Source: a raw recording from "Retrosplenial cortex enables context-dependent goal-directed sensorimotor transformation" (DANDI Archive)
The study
Thirsty head-fixed mice learn to lick for water within 1 s of a 3 ms deflection of one whisker, but only while one of two background noises plays (alternating every 20 trials); licking after a 10 ms tone is always rewarded. The authors ask how context changes the flow of cortical activity from sensation to movement.

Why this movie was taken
It is one of many sessions, not chosen for what it shows. Awake mouse PB175, left dorsal cortex through the cleared skull, widefield jRGECO1a (mouse line inferred): brighter means more neuronal population calcium, but blood volume also alters brightness, uncorrected. Single cells are not resolved. One dF/F panel, each pixel's 25th percentile subtracted, -2.1% (black) to +9.5% (white). Anterior right, lateral up, midline along the bottom; the top right corner is outside the brain and can flicker with movement. 15 raw frames averaged per frame (0.15 s), 0-29.85 s; 27.8 µm pixels before 2x enlargement. Pink noise (whisker rewarded). Events: 2.9 s whisker deflection, first lick ~3.2 s, water; 16.5 s no-stimulus trial, no lick response; 28.5 s tone, first lick ~28.8 s, water. Other movements are not listed. Approximate atlas positions (x from left, y from top, %): whisker S1 (36,42), whisker S2 (34,26), auditory (26,18), tongue/jaw S1 (61,41), tongue/jaw M1 (74,52), anterolateral motor (80,66), whisker M1/M2 (70,81), retrosplenial (43,90).

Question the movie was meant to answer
Does dorsal cortical brightness change around the whisker, no-stimulus and tone trials, and if so where and when?

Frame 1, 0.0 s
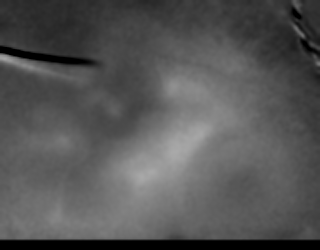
The dorsal cortex of this awake mouse is already active before any stimulus, and unevenly so. Its sensory and motor areas are linked by long-range axons. Whisker deflection normally drives brainstem, then thalamus, then whisker S1 and S2, which excite whisker motor cortex. Licking engages tongue/jaw sensorimotor and anterolateral motor areas. Calcium enters neurons when they spike and receive input, so jRGECO1a reports summed population activity, though blood volume also contributes. In pink noise a whisker deflection predicts water, so the experiment asks how activity passes from whisker areas to licking areas, compared with a tone trial and a trial without stimulus.

Now, 2.9 s before the deflection, signal is moderately raised in an oblique band medial to tongue/jaw S1 and anteromedial to whisker S1, probably limb and trunk sensorimotor cortex, with another patch near tongue/jaw S1. Posture, limb or orofacial movement could produce this, but none is recorded here, and spontaneous or arousal-related activity is equally possible. Whisker S1 and S2 are comparatively quiet apart from a faint patch in S1, and whisker motor cortex is not selectively active. The sharp dark streak beside auditory cortex, with its bright edge, is probably a displaced vessel, so activity there should be read cautiously.

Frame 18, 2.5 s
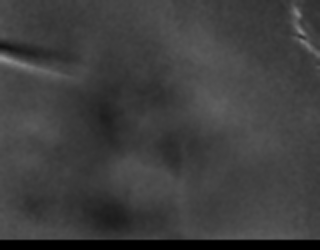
The limb and trunk sensorimotor cortex goes through a strong bout of activity and then falls quiet just before the whisker stimulus. Its populations surge by 0.5 s, dip slightly, recover at 1.2 s and stay active until 2.1 s. The signal concentrates in the posteromedial part, probably hindlimb and trunk cortex, while the anterolateral arm, probably forelimb cortex, weakens and partly returns at 2.1 s. Such a local, sustained response would suit a body or limb movement, with feedback from muscles and skin adding to motor drive. Probable visual cortex joins briefly, brightest at 0.6–0.8 s, as it would if arousal, movement or visual input spread beyond the body map. Shifting edges at the vessel and brain border fit movement but do not prove it, and spontaneous activity remains possible.

Between 2.1 and 2.5 s the limb activity collapses, faster than blood volume alone would readily explain, so neuronal calcium probably fell as firing stopped. Whisker S1 and S2 stay low by comparison, apart from a brief patch in S1 at 1.8 s. At 2.5 s, 0.4 s before the deflection, cortex is nearly uniformly quiet, with no selective rise in whisker or licking areas to suggest preparation.

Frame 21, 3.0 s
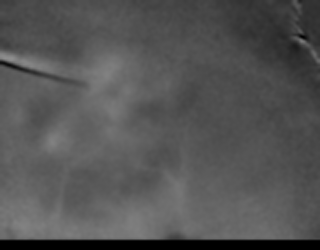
Cortex switches from a quiet state to widespread activity at 3.0 s, within about 0.1–0.25 s of the whisker deflection. Up to 2.9 s, the medial parietal and retrosplenial region stays low, and only small, faint patches appear in and anterior to whisker S1. At 3.0 s nearly the whole hemisphere is brighter, with local peaks in whisker S2, whisker S1 and a posterior site that is probably visual cortex. Whisker S1 and S2 gain about 2.5–3%, but retrosplenial cortex gains most, about 4%, reversing from dim to bright.

The S1 and S2 peaks fit sensory input arriving through thalamus, with S1–S2 connections spreading it. Whisker motor cortex gains about 2.3%, more than tongue/jaw and anterolateral motor areas, which gain 1% or less before the first lick at about 3.2 s. That order would suit whisker input reaching whisker motor cortex first, but its rise forms no separate peak within the broad medial one.

This onset is faster than a typical blood-volume response, but the vessel streak has reversed contrast, so the brain probably shifted. Calcium-insensitive fluorescence can also change diffusely around trials, so the local S1 and S2 peaks are better evidence of neuronal activity than the global rise, which body movement or arousal may partly drive.

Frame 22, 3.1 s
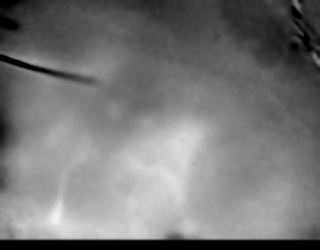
Activity moves beyond the whisker areas into a strong, movement-like pattern as the mouse begins to lick. Most of the hemisphere brightens, but the limb and trunk sensorimotor cortex rises most, changing from one of the darker regions to a bright field with a sharp anterior border. It is strongest just medial to tongue/jaw S1, probably in forelimb cortex. Retrosplenial and medial posterior cortex become equally bright, while whisker S1 and S2 no longer stand out.

Motor drive and sensory feedback from a body movement accompanying the lick probably contribute, alongside arousal. Whisker motor, tongue/jaw and anterolateral motor areas rise moderately without a sharp peak, and a medial frontal patch is somewhat brighter. Because this frame averages about 3.15–3.30 s and the first lick falls at about 3.2 s, lick preparation cannot be separated from execution.

The darker vessel streak, dark posterior edges and bright vessel-like lines suggest stronger brain displacement, so those fine features are not reliable calcium signals. Midline and frontal cortex also brighten somewhat in task-performing mice with a calcium-insensitive label (PMC8285666), so part of the midline rise may not be neuronal.

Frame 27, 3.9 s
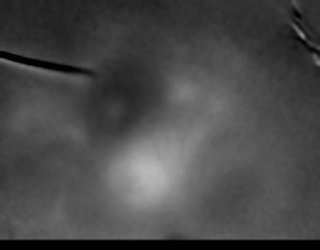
Cortex shifts from the widespread activation around the first lick to two local sites, probably processing movement and mouth contact. Most of the hemisphere dims from 3.3 s, while a patch at tongue/jaw S1, just emerging at 3.3 s, peaks near 3.5–3.6 s and fades by 3.9 s. This timing, after the first lick, fits touch from the tongue, spout and water, together with licking-related drive.

Limb activity moves posteromedially. The probable forelimb field fades first, while a hindlimb/trunk focus forms at 3.5 s, peaks around 3.6–3.8 s and still dominates at 3.9 s, perhaps reflecting a postural adjustment. Whisker S1 falls to near baseline except for a small central spot, so its stimulus-related activity has mostly ended; active inhibition is not shown. Whisker motor cortex is also relatively dim, and anterolateral motor cortex has no distinct peak.

Calcium clearance as firing falls probably explains much of the dimming, but rising blood volume could add to it.

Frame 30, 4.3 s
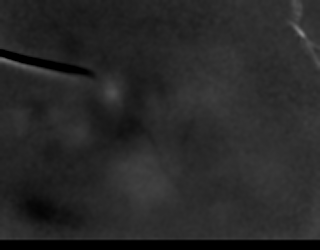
The cortical response to the whisker-and-lick episode now dies away, leaving most of the hemisphere near its quiet, pre-stimulus level about 1.4 s after the deflection. The hindlimb/trunk focus fades in place, step by step, to a faint trace. The tongue/jaw S1 patch, with a weaker anterior neighbour, survives to 4.1 s and has largely merged into the background by 4.2 s. Movement-related firing and sensory feedback have probably subsided, with calcium being cleared from neurons, while delayed blood-volume changes may deepen the dimming. Licking may still continue, since only the first lick is recorded.

Against this decline, a small focus appears at the lateral side of whisker S1, toward S2, at 4.2 s and strengthens by 4.3 s. It lies lateral to the spot seen at 3.9 s, which had faded, so it is probably new local activity. Self-generated whisker movement or touch could explain it; no second deflection is listed. A dark posteromedial patch also appears at 4.3 s, but reduced activity there cannot be separated from vascular or displacement effects.

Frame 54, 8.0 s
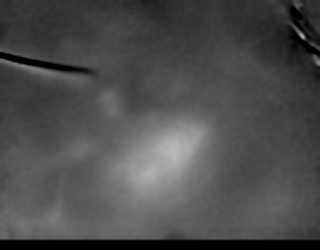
Cortex leaves its post-lick quiet and generates new activity with no listed stimulus, first in sensory areas and then in limb and trunk cortex. The focus lateral in whisker S1 is weak at 5.0 s, but by 5.6 s activity there is stronger and extends anteriorly, while retrosplenial cortex is dim. A posterior field, probably visual cortex, then dominates at 6.2–6.8 s and collapses within about 0.3 s, so that by 7.1 s its medial part is a compact dark patch while central whisker S1 is brighter. A band along posterior and anterior whisker S1 remains at 7.4 s. Self-generated whisking, visual input or spontaneous activity could drive these changes; blood volume may add to the slower posterior rise but is too slow for its abrupt end, which suggests that firing dropped.

Between 7.7 and 8.0 s, limb and trunk cortex changes from dim to the strongest site, in the same oblique band as before the deflection, and the rest of the hemisphere brightens more modestly. The altered brain border fits a body movement with arousal. Tongue/jaw and anterolateral motor areas show no distinct peak as the bout begins, so this pattern is not specific to the whisker-lick sequence.

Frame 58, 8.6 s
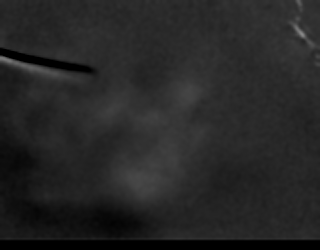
A brief movement-like bout is ending, and its activity shifts among body-map areas as it does so, much as it did after the first lick. The limb and trunk cortex is already past its peak by 8.1 s. Its probable forelimb part fades fastest, leaving the hindlimb/trunk part as the strongest site until only a trace remains at 8.6 s.

As the limb signal falls, a compact focus appears at 8.1 s at the posterolateral side of tongue/jaw S1, with a weaker neighbour further anterolateral, and both weaken from 8.2 s. This is the same site that was active after the first lick, now engaged about 0.15 s after the limb peak without any listed reward. An unlisted lick, chewing or face touch could explain it. Anterolateral and whisker motor cortex show no matching peak. A small spot in central whisker S1 persists to 8.2 s, perhaps from whisker movement.

The rapid dimming fits falling firing and calcium clearance. Retrosplenial and posteromedial cortex turn darkest at 8.6 s, where delayed blood volume could add to reduced activity.

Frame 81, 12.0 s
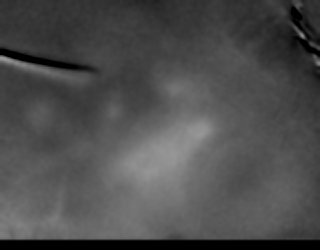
Whisker cortex becomes active on its own here, and limb cortex then launches a weak and a stronger movement-like bout, all without a listed stimulus. At 9.2 s central whisker S1 brightens while a separate patch appears at whisker M1/M2, against an otherwise quiet hemisphere. These areas are reciprocally connected, so self-generated whisking could engage both, although spontaneous coupling would look alike. S1 lapses by 9.3–9.5 s while the motor patch fades more slowly. From 9.8 s S1 is active again, narrowing to a compact spot strongest at 9.9 s.

A weak limb and trunk bout follows at 10.4–10.5 s, with a patch posterolateral to tongue/jaw S1. As it ends, probable visual cortex drops below the display minimum at 11.0–11.3 s, probably because firing fell, though blood volume rising after the bout could deepen it.

By 12.0 s the limb and trunk band surges again, with a focus at its probable forelimb end, and retrosplenial and medial posterior cortex brighten broadly. Shifted vessel and border edges fit body movement with arousal. Because this pattern recurs without the whisker stimulus, the similar limb activation at 3.1 s probably reflects movement more than whisker-to-lick processing.

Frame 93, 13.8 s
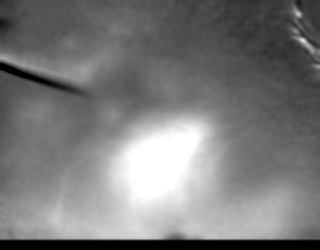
Limb and trunk cortex escalates from a moderate bout into the strongest activation seen so far, again without a listed stimulus. Its hindlimb/trunk part gains strength first, to 12.9 s, and dips slightly at 13.2 s. By 13.5 s the probable forelimb part re-emerges as a second focus, and by 13.8 s both merge into a field beyond the display maximum, so its true peak and inner structure are hidden. That 0.3 s surge is too fast and local for blood volume alone. It suggests many limb and trunk neurons firing together, probably in a vigorous body movement with strong sensory feedback; the reversed vessel edges fit brain displacement.

The patch at posterior tongue/jaw S1 peaks at 12.3 s and is gone by 12.6 s, while probable visual cortex rises briefly at 12.9 s. Whisker S1 stays dim from 12.6 to 13.5 s, through lower activity or blood-volume change, then partly recovers. At 13.8 s midline and medial frontal cortex also brighten, perhaps through arousal or movement drive, but anterolateral motor cortex forms no peak.

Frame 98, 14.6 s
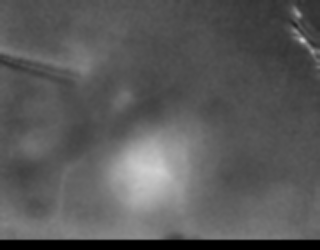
The limb and trunk cortex is coming down from its strongest bout, and for the third time its parts switch off in order. The probable forelimb part fades first, largely gone as a distinct focus by 14.3 s, while the hindlimb/trunk part stays above the display maximum until 14.3 s and is still the strongest site at 14.6 s. The gradual fall over about 0.7 s fits declining firing plus the indicator's own slow decay, so firing may have dropped sooner than the signal. Lasting hindlimb or postural drive could keep this part active, but a higher starting peak would also make it outlast its neighbour.

Midline and medial frontal cortex dim in parallel, as expected if arousal or movement drive is subsiding. Probable visual cortex forms a brief focus at 14.1 s that weakens by 14.6 s. At 14.6 s a compact spot appears in central whisker S1, perhaps from self-generated whisking. Dark posteromedial patches from 14.4 s resemble those after earlier bouts, where delayed blood volume may add to reduced activity.

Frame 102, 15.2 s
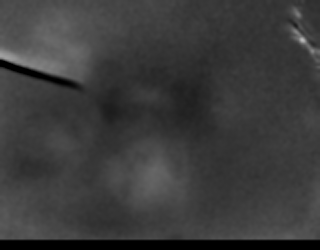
The limb and trunk cortex finally ends its strongest bout, leaving the hemisphere close to quiet about 1.3 s before the no-stimulus trial. Its hindlimb/trunk part does not simply decay: it drops by about a third from 14.6 to 14.7 s, rebounds part of the way at 14.8 s, then falls to a weak remnant at 15.2 s. The indicator's own decay can only fall, so the rebound suggests renewed firing, perhaps another small postural adjustment or hindlimb movement. The brain may also contribute: most of the hemisphere dips and recovers with it, and the vessel streak returns to its dark resting look at 14.7 s, so a shift could exaggerate the dip.

The compact spot in central whisker S1 is lost by 14.7 s, leaving only faint patches. By 15.2 s, posterior whisker S1 and tongue/jaw S1 are the dimmest areas, through reduced firing or delayed blood-volume increase. Posteromedial cortex darkens at 14.7 s but recovers by 14.8 s, too quickly for blood volume to be a likely cause. Motor areas show no new focus.

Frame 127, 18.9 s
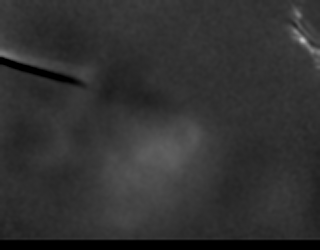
The cortex passes through the no-stimulus trial without the rapid hemisphere-wide rise that followed whisker deflection, and instead shows local activity that was already under way. Probable visual cortex and posterior whisker S1 are brightening at 16.4 s, just before trial onset, so the trial did not trigger them. The visual field keeps growing to 16.7–16.8 s, about 3.7%, and is still present at 17.1 s. Over the same time anterior whisker S1 and tongue/jaw S1 become dim and motor areas show no peak, consistent with no lick response, although a brief event could be missed.

By 17.7 s visual cortex drops below the display minimum, while medial whisker S1 and a broad area around tongue/jaw S1 brighten, perhaps from whisker or orofacial movement. The dark field has largely recovered by 18.2 s. A brief pause in firing could explain this rapid reversal; blood volume may contribute but would normally recover more slowly. Posteromedial cortex then dims briefly. By 18.9 s limb and trunk cortex rises moderately, with a stable vessel giving little sign of vigorous movement.

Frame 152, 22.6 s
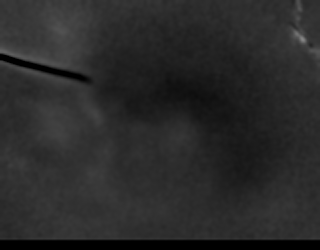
Cortex runs through another movement-like bout without a listed stimulus, then shifts between posterior and anterior activity. Limb and trunk activity first weakens while probable visual cortex brightens at 19.5 s. The limb band surges at 19.8 s, strongest at its probable forelimb end, and by 20.1 s it is fading there and more even along its length, with a visual focus and a small spot beside tongue/jaw S1; the altered brain border fits body movement.

By 20.7 s this activity has collapsed, and probable visual cortex falls below the display minimum. It stays there for about 1 s, to 21.6 s, ending as a compact field while a broad arc around tongue/jaw S1 and a spot in medial whisker S1 brighten. Visual cortex leaves the floor within 0.15 s and rebounds fully by 22.1 s; by 22.6 s tongue/jaw S1 and the frontal areas are the dimmer ones.

A similar pairing at 17.7 s could mean a recurring cortical state rather than a no-stimulus trial effect, though the visual trough at 11.1 s came without tongue/jaw brightening. Sustained reduction of visual firing could explain the trough; rising blood volume after the bout may deepen it, but so abrupt a rebound argues against blood alone.

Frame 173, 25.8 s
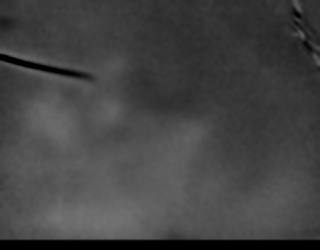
Cortex runs through another movement-like bout without a listed stimulus, then returns to local sensory activity before a second, broader rise. Just before the bout, at 23.1 s, probable visual cortex brightens while retrosplenial cortex drops to a compact dark patch. The limb and trunk band surges at 23.6 s, strongest at its probable forelimb end, and retrosplenial cortex recovers; the altered brain border fits body movement. At 23.7–23.9 s a compact focus appears at the posterolateral side of tongue/jaw S1 as the limb signal falls, while visual cortex peaks. An orofacial movement again seems to join the bout, without a listed lick.

The limb signal has collapsed by 24.3 s, leaving a patch between whisker S1 and tongue/jaw S1. At 24.8 s lateral whisker S1 and visual cortex are active while tongue/jaw S1 is dim, a trough gone by 25.2 s, so reduced firing is likelier than blood volume alone. Visual cortex strengthens to about 3% at 25.5 s, perhaps from visual input or spontaneous activity.

By 25.8 s retrosplenial, limb and medial frontal cortex brighten together, with a separate spot in posterior whisker S1. Border changes again suggest movement with arousal. The tone is still 2.7 s away, so this is ongoing background activity, not a response to it.

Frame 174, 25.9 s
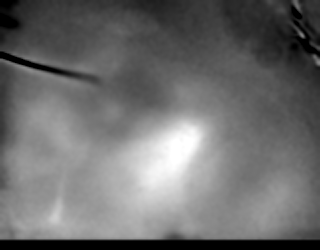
Limb and trunk cortex erupts into one of its strongest bouts, turning the modest medial rise at 25.8 s into a field beyond the display maximum within about 0.15 s. Many neurons there probably fire together, driven by a vigorous body movement and its sensory feedback; blood volume alone is too slow and diffuse for this. The probable forelimb end is strongest and sharply bounded anteriorly, while activity grades posteromedially into hindlimb/trunk cortex. The bouts at 12.0, 19.8 and 23.6 s also began strongest at the forelimb end; only the later build-up to 13.8 s was led by hindlimb/trunk cortex.

Retrosplenial cortex was among the brightest areas just before, so medial cortex may have engaged slightly earlier through arousal or movement preparation. It, probable visual cortex and medial frontal cortex brighten further, but far less. Whisker S1 rises weakly, tongue/jaw S1 moderately, and anterolateral motor cortex forms no peak, so this does not resemble a whisker response. The sharp posteromedial streak is probably a displaced vessel. The tone remains about 2.6 s away.

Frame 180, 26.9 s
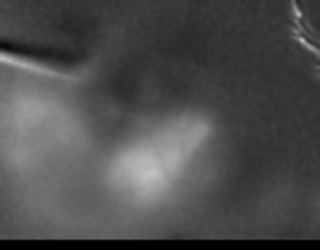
Limb and trunk cortex passes its strong bout from the probable forelimb part to the hindlimb/trunk part, then starts to shut down. Activity above the display maximum spreads posteromedially by 26.3 s while the forelimb end narrows by 26.4 s. By 26.9 s a hindlimb/trunk focus is strongest, though the forelimb arm is still visible. Because the forelimb end led at 25.9 s yet weakened first, a higher starting peak alone, considered at 14.6 s, is less likely to explain the hindlimb part's persistence; later postural drive or feedback is plausible.

Probable visual cortex strengthens to about 26.1 s and holds until 26.4 s, then dims and partly recovers by 26.9 s. Frontal and lateral cortex dim abruptly between 26.4 and 26.6 s, consistent with falling firing as movement or arousal subsides. The vessel and border edges shift just beforehand, so displacement may exaggerate this drop. Whisker S1 and tongue/jaw S1 become dim, with no whisker- or lick-like pattern 1.6 s before the tone.

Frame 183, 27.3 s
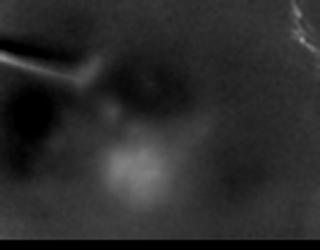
Limb and trunk cortex is finishing its strong bout in the now familiar order, while probable visual cortex swings from active to strongly depressed. The probable forelimb arm fades to a trace by 27.3 s, but the hindlimb/trunk focus declines gradually in place and remains the strongest site. That fits continuing postural drive, slow indicator decay, or both.

Probable visual cortex dims from its posteromedial side first, keeping a patch nearer whisker S1 at 27.0 s, then a lateral field falls below the display minimum by 27.3 s. A marked reduction in firing is likely; rising blood volume after the bout could deepen the trough. Unlike at 17.7 and 21.5 s, tongue/jaw S1 does not brighten, so the recurring paired state proposed at 22.6 s is not a fixed pairing.

Anterior whisker S1 and cortex toward tongue/jaw S1 also darken, leaving a small central whisker S1 spot more distinct, perhaps from whisking. Motor areas show no focus 1.2 s before the tone.

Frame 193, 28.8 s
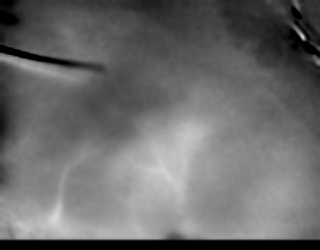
Auditory cortex responds to the tone, and the hemisphere then enters a movement state as the mouse starts to lick. Beforehand the hindlimb/trunk focus is largely gone by 28.1 s, and probable visual cortex recovers from its trough, then falls below the display minimum again at 28.4–28.5 s, so this second trough begins before the tone.

In the frame averaging 28.65–28.80 s, a focus lights up in auditory cortex, lateral to the vessel streak, with its strongest signal of the movie. Sound normally reaches it through the auditory thalamus. It weakens by 28.8 s and is nearly gone by 29.0 s, a brief sensory response. The displaced vessel nearby could distort its edges, but the focus lies clear of it. Limb, retrosplenial and frontal cortex rise in the same frame, just before or around the first lick at about 28.8 s.

By 28.8 s the probable forelimb cortex is strongest, with posteromedial and medial frontal cortex also bright and whisker S1 comparatively dim. This resembles 3.1 s, supporting shared lick, body movement and arousal signals after different sensory inputs. Preparation and execution remain inseparable.

The vessel tree emerging from 27.8 s probably reflects blood changes after the bout; later border shifts suggest displacement.

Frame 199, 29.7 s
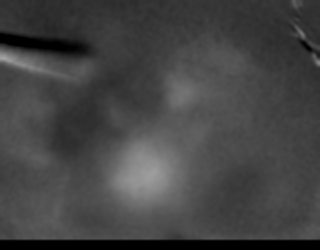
Cortex narrows from the hemisphere-wide movement state around the first lick to the same local sites, in the same order, as in the whisker trial. Tongue/jaw S1 emerges as a patch at 28.9–29.1 s and peaks at 29.3 s, probably from contact with the tongue, spout and water plus licking drive. It has largely merged into its surroundings at 29.4 s, but a weak patch is visible at 29.7 s, so some orofacial activity may continue.

The probable forelimb focus recedes while hindlimb/trunk cortex strengthens from 29.3 s, peaks at 29.4–29.6 s and then fades in place. This sequence follows both tone and whisker trials, and bouts without a listed stimulus also add tongue/jaw activity to limb activity, so it probably reflects coordinated body and mouth movement with feedback rather than a particular cue.

Whisker S1 stays dim around a small central spot, perhaps from self-generated whisking. Frontal and retrosplenial cortex are dimmer by 29.4 s, as expected if arousal subsides; rising blood volume may contribute. The auditory response is over. Anterolateral and whisker motor cortex show no distinct peak, so no cue-to-motor relay is resolved.

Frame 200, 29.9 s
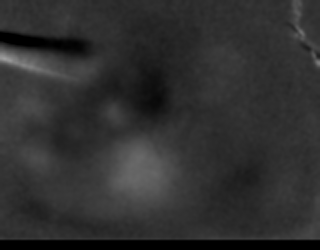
Cortex is shutting down the lick-related episode about 1 s after the first lick, much as it did after the whisker trial. Most of the hemisphere dims within 0.15 s. The tongue/jaw S1 patch is lost as a distinct focus, so mouth contact or licking drive has probably weakened. The hindlimb/trunk focus dims in place but remains the strongest site, so posture-related firing, slow indicator decay or both may outlast the orofacial signal.

Cortex between whisker S1 and tongue/jaw S1 goes furthest, becoming a compact trough near the display minimum. The vessel streak barely changes, so gross displacement is unlikely. Firing there probably fell, with rising blood volume possibly deepening the trough; active inhibition is not shown. The small central whisker S1 spot persists, standing out as its surroundings darken, perhaps with whisking.

A dim frontal patch near whisker motor cortex deepens slightly, and no motor area forms a focus. Both rewarded trials thus end in similar lick- and movement-related activity, though one trial of each cannot establish a rule.

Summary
Dorsal cortex links whisker, body, mouth and motor areas through thalamic input and long-range axons. Here it alternated between quiet and hemisphere-wide activity, mostly without listed stimuli. Limb and trunk sensorimotor cortex dominated. It was active at 0–2.1 s, quiet by 2.5 s, and surged around 8.0, 10.4 (weakly), 12.0, 13.8, 19.8, 23.6 and 25.9 s. The bouts at 13.8 and 25.9 s exceeded the display maximum. Movement with sensory feedback and arousal probably drove them, but was not recorded.

After whisker deflection at 2.9 s, S1, S2 and most of the hemisphere brightened by 3.0 s. At 3.1 s, around the first lick, limb cortex took over. Tongue/jaw S1 peaked near 3.5 s and hindlimb/trunk cortex at 3.6–3.8 s, before near-quiet at 4.3 s. After the tone at 28.5 s, auditory cortex flashed at 28.7 s, and the same limb, tongue/jaw, hindlimb order followed from 28.8 to 29.9 s. Between bouts, patches came and went in whisker S1 and probable visual cortex. Rapid local changes suggest neuronal calcium. In a calcium-insensitive control mouse, diffuse changes of 1–3% also accompanied trials but formed no such foci, so the global rises are less certain than the local ones.

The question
Yes for where and when, only partly for why. At 3.0 s, whisker S1, whisker S2 and probable visual cortex formed local peaks within a global rise that was largest in retrosplenial cortex, before the first lick. By 3.1 s limb, retrosplenial and medial cortex dominated, followed by tongue/jaw S1 near 3.5 s. In the tone trial, auditory cortex reached its brightest value of the movie at 28.7 s and had nearly faded by 29.0 s; limb and medial cortex rose at 28.7–28.8 s, tongue/jaw S1 peaked at 29.3 s and hindlimb/trunk cortex at 29.4–29.6 s. The two cues thus opened with different sensory areas and converged on one movement-like pattern. Around 16.5 s, only local changes appeared, some already under way at 16.4 s. One trial each, unrecorded movement, uncorrected blood signal and 0.15 s averaging prevent attribution to context or lick preparation.

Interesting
1. Limb cortex usually switched on strongest at its probable forelimb end, tongue/jaw S1 joined within about 0.3 s, and hindlimb/trunk signal lasted longest in the strong bouts. Tongue/jaw foci appeared in unlisted bouts too (8.1, 10.4, 12.2, 20.1 and 23.9 s). This could be a stereotyped body-and-mouth movement that rewarded licking shares. The order is fairly certain in strong bouts, unclear at 10.4 s, and its cause unknown. Body and face video with blood-corrected imaging would test it.

2. Probable visual cortex fell below the display minimum at 11.0–11.3, 17.7–17.9, 20.7–21.6, 27.3 and 28.4–28.5 s. Most troughs followed limb bouts, so blood volume may deepen them, but they began or ended within 0.15–0.5 s and nothing as local appeared in the calcium-insensitive control. Reduced visual firing is likely. A pairing with brighter tongue/jaw S1 is doubtful, since it failed at 11.1 and 27.3 s. Electrophysiology with pupil tracking and haemodynamic correction would test it.

3. Whisker S1 formed compact spots without listed deflections: lateral at 4.3–5.7 s, central at 9.9 and 11.8 s, medial at 17.7–18.3 s. Different whiskers' barrels might be engaged by self-generated touch or whisking. This is speculative, since displacement shifts positions. Whisker video, barrel mapping and image registration would test it.

